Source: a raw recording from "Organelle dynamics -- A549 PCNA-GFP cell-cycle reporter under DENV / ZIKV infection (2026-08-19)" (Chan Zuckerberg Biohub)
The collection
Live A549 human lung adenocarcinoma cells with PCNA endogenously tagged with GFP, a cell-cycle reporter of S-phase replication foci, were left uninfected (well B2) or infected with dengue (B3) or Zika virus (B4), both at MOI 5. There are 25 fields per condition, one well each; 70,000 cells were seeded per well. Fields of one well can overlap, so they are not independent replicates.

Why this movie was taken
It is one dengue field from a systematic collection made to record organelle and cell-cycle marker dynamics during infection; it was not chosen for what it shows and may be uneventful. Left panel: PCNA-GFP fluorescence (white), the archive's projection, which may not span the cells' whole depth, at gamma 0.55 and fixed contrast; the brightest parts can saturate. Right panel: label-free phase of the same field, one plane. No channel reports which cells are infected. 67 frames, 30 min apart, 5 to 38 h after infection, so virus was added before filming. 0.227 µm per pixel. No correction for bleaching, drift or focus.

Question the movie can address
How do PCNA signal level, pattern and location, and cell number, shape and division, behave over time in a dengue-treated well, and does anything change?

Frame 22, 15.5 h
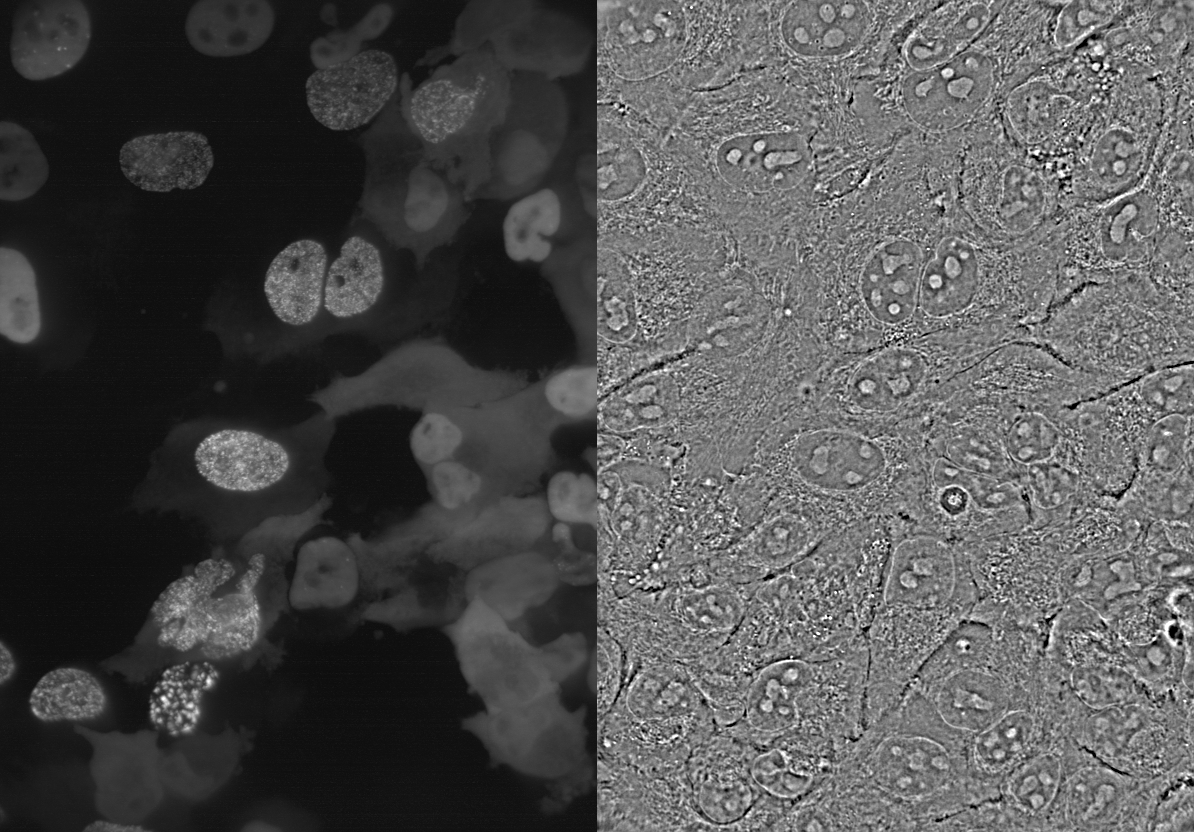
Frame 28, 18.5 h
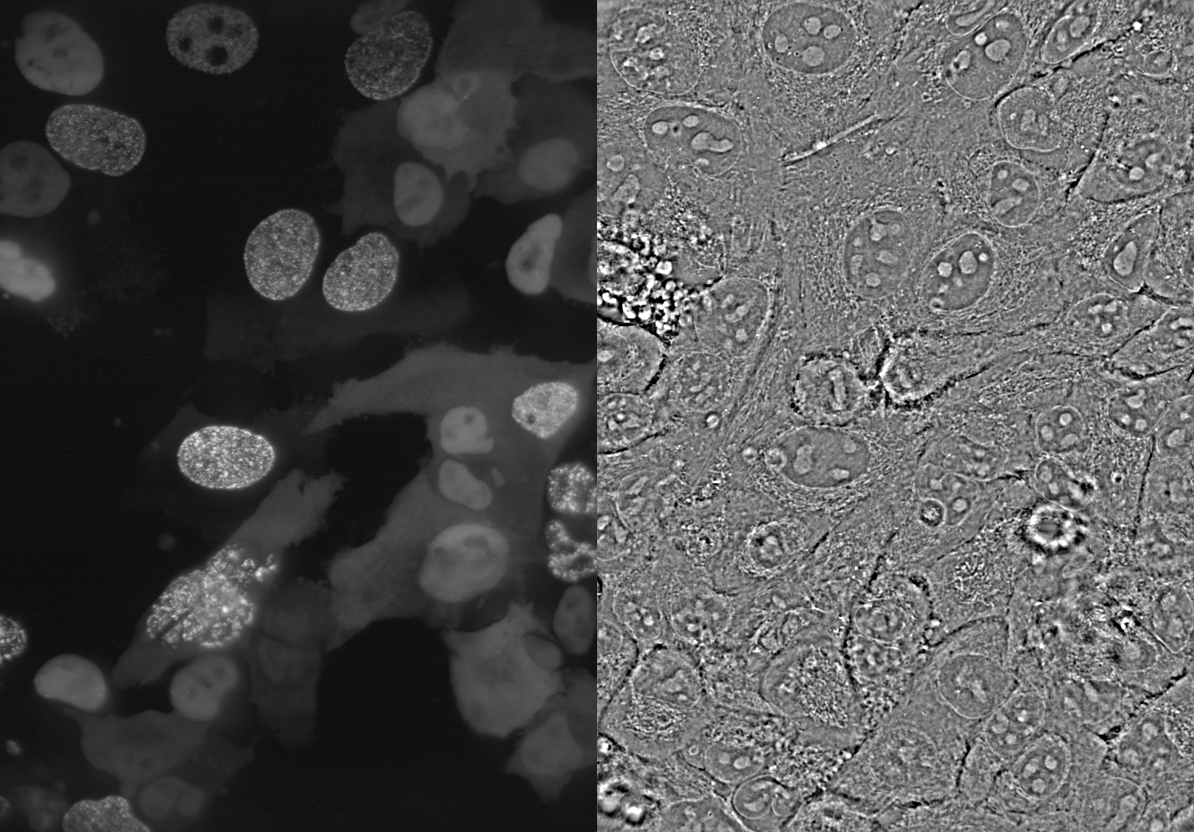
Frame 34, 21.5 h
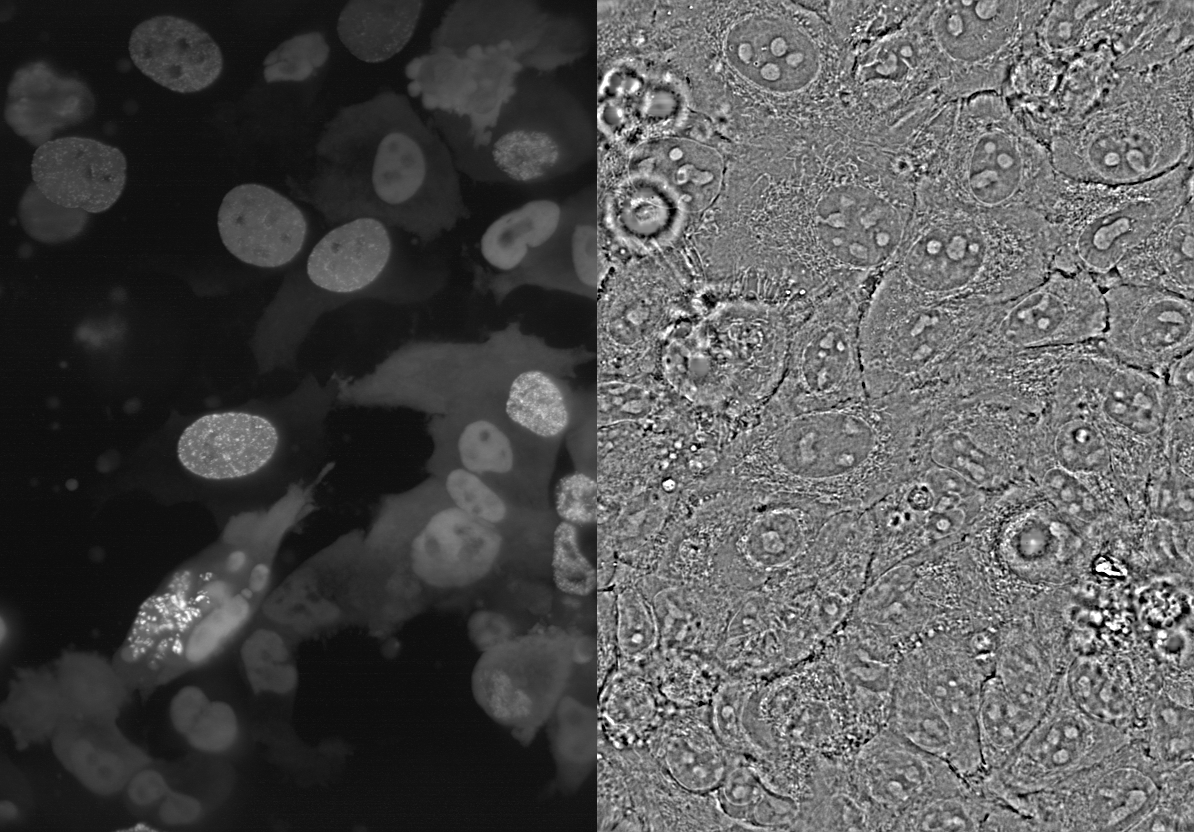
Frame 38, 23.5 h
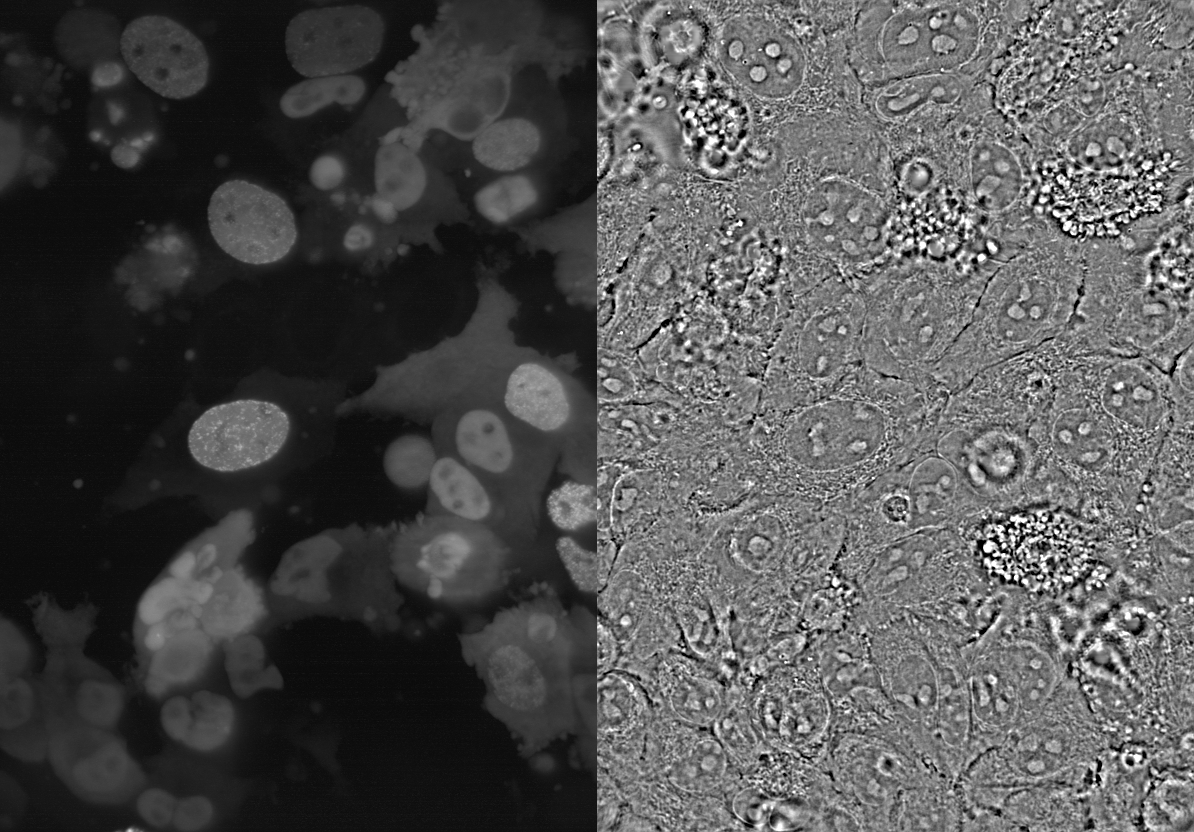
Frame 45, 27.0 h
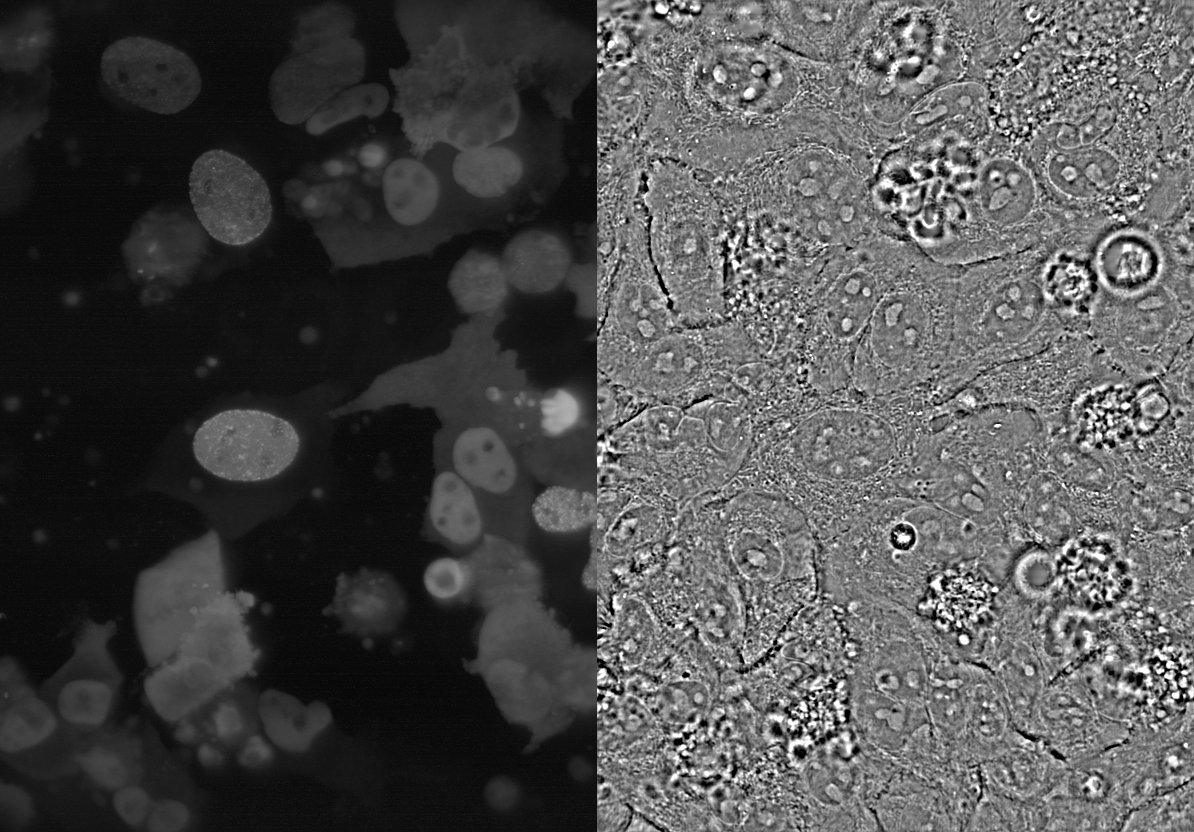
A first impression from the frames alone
Nuclei of different S-phase ages drop most PCNA foci within about 3.5 h without a late-S cluster stage. Seen: between 19.0 and 22.5 h these nuclei go from dense fine foci to near-smooth PCNA with sparse spots, often within one 30 min interval. Earlier exits here (the bright nucleus at 10.0-10.5 h, the central-lower one at 14.0-15.0 h) passed through large clusters first. The nuclei had replicated for about 6-13 h, and the first deaths occur in the same window. Established: PCNA foci mark loaded clamps, and ATAD5 unloads PCNA from stalled forks in other human cells [PMC6914801]. Inference: replication is interrupted by a stress spread across the population. A brief cluster stage missed between frames is possible for one nucleus but unlikely for all.

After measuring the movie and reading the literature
DNA-copying spots vanish early in dengue-treated cells
In one dengue-treated field, seven of seven followed cells lost the fluorescent spots that mark DNA copying between 19 and 22.5 hours after virus was added (five of them clearly without the usual end-of-copying stage) and none of the seven then divided, whereas all 18 scored cells from the uninfected well passed through that stage; whether copying was unfinished, and whether infection caused it, was not tested.

What could not be tested comes first: no DNA content, no EdU, no infection marker, one well per condition, no blind scoring. So what follows shows an event, not its cause.

A cell copying its DNA shows PCNA in spots. In normal cells of this line fine spots give way to large bright clusters, these vanish, the nucleus is smooth through G2, and the cell divides. In two uninfected fields 18 of 18 scored exits passed through clusters, and by eye 17 of 18 divided 2-9 h later; the last ran out of film.

In the main dengue-treated field six of six exits before 19 h were normal. Then seven of seven followed nuclei, which had entered S between about 7.5 and 16 h, lost their foci between 19 and 22.5 h: five within about one 30 min step, two gradually. Five clearly skipped the clusters; the other two had coarsened and are ambiguous. On the automatic rule alone the comparison is 0 of 5 against 18 of 18.

None of the seven divided by 38 h; three died in 2-4 h, four stayed undivided over 15 h. Foci returned for a while in two of seven, which argues that copying was not simply finished.

Three measurements weigh against. The cluster stage lasted a single frame in two of six early exits here, so one missed stage is possible. One Zika exit with visible clusters scored as low as the odd nuclei. And nuclei with foci also became rarer in an uninfected field.

Image making: the projection may not span the nucleus, and gamma, video compression and low signal can flatten faint foci, most of all in the dim nuclei N4 and N5. It is unlikely to explain N1 and N2, touching nuclei of similar brightness that switched 1.5 h apart, one smooth while the other was sharp. No frames were averaged.

Both other dengue fields show it: three measured cases at 19.5-24.5 h, with probable ones from about 14 h, beside about ten normal exits. One Zika field showed none in seven. The bunching in the main field is therefore not a proven population-wide wave; cell-by-cell onset fits better.

The nearest opened paper shows hydroxyurea erasing late patterns while foci persist and cells divide (PMC3447815). A possible cause is the PKR stress response, which peaks at 24 h in dengue-infected A549 (PMC10653888); fork stalling (PMC6914801), p21, early death or a G2 block remain open. New, as far as nine searches show, is the event itself. Decisive: EdU, DNA content and envelope staining in the same filmed nuclei, in replicate wells.

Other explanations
Not mutually exclusive. (1) Fork stalling by DNA damage or dNTP shortage with PCNA unloading: about 25%. For: ATAD5 removes PCNA from hydroxyurea-stalled forks. Against: under low-dose hydroxyurea small foci persist and cells finish S and divide. (2) p21 or CDK loss (A549 has wild-type p53, a check abstract): about 15%, untested. (3) Early death or metabolic decline: about 20%. For: 3 of 7 die in 2-4 h and deaths start in the same window. Against: 4 of 7 persist over 15 h. (4) S phase finished, with a weak or altered late pattern, then a G2 block: about 20%. For: N4 and N6 spent about 12-13 h in S and coarsened; the cluster stage lasted one frame in 2 of 6 early main exits; dengue-treated cells may simply arrest in G2. Against: N5 and N7 had only about 6 h in S; foci return in N1 and N3. (5) A difference of well, light dose or medium unrelated to virus: about 10-15%; one well per condition, so not excluded. (6) Focus, depth or bleaching: under 5% (N1 smooth while touching N2 is sharp at 19.0-20.0 h).

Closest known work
Nearest opened: PMC3447815, live endogenous PCNA in HeLa: low-dose hydroxyurea removes mid- and late-S patterns. Same: missing late pattern. Differs: foci persist, cells finish S and divide, no virus. PMC10653888 (opened): dengue 4 and Zika in A549, PKR stress response peaks at 24 h, translation arrest with dengue 4 only; no PCNA or cell cycle in the passages read. PMC6914801 (opened): ATAD5 unloads PCNA at stalled forks; mechanism, no virus. PMC9093132 (opened): Zika causes DNA damage and unscheduled mitosis in neural progenitors; here no division follows. Abstract only: PMC9606669 (Zika DNA breaks), PMC9937006 (coronavirus S arrest through DNA polymerase delta), PMC3966871 (dengue A549 proteomics). Left as new: sudden loss of PCNA foci in single live cells of a dengue-treated culture, skipping the cluster stage, without later division and with occasional return of foci.

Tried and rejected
First threshold segmentation mixed cytoplasm and nuclei; replaced. Low-contrast automatic detections rejected: main 21.5 h (trace jumps between objects), other3 36.0 h and other5 35.0 h (no real exit), Zika 23.0 and 30.0 h (foci persist); Zika 8.5 h kept as normal because clusters are visible though t is 0.23. The rejections were made by eye and not blind. Control fields were scored automatically only (median t > 0.13 needed), so a faint control exit like N7 could have been missed. The overlap test between fields failed its own positive control: field independence unproven, though fields look different. Tracks were lost for the B3_0014 events at about 14 and 22-23 h and the 17 h one was weak, so these are by eye only. The multi-lobed lower-left cell and right-edge multinucleate cells were not scored.

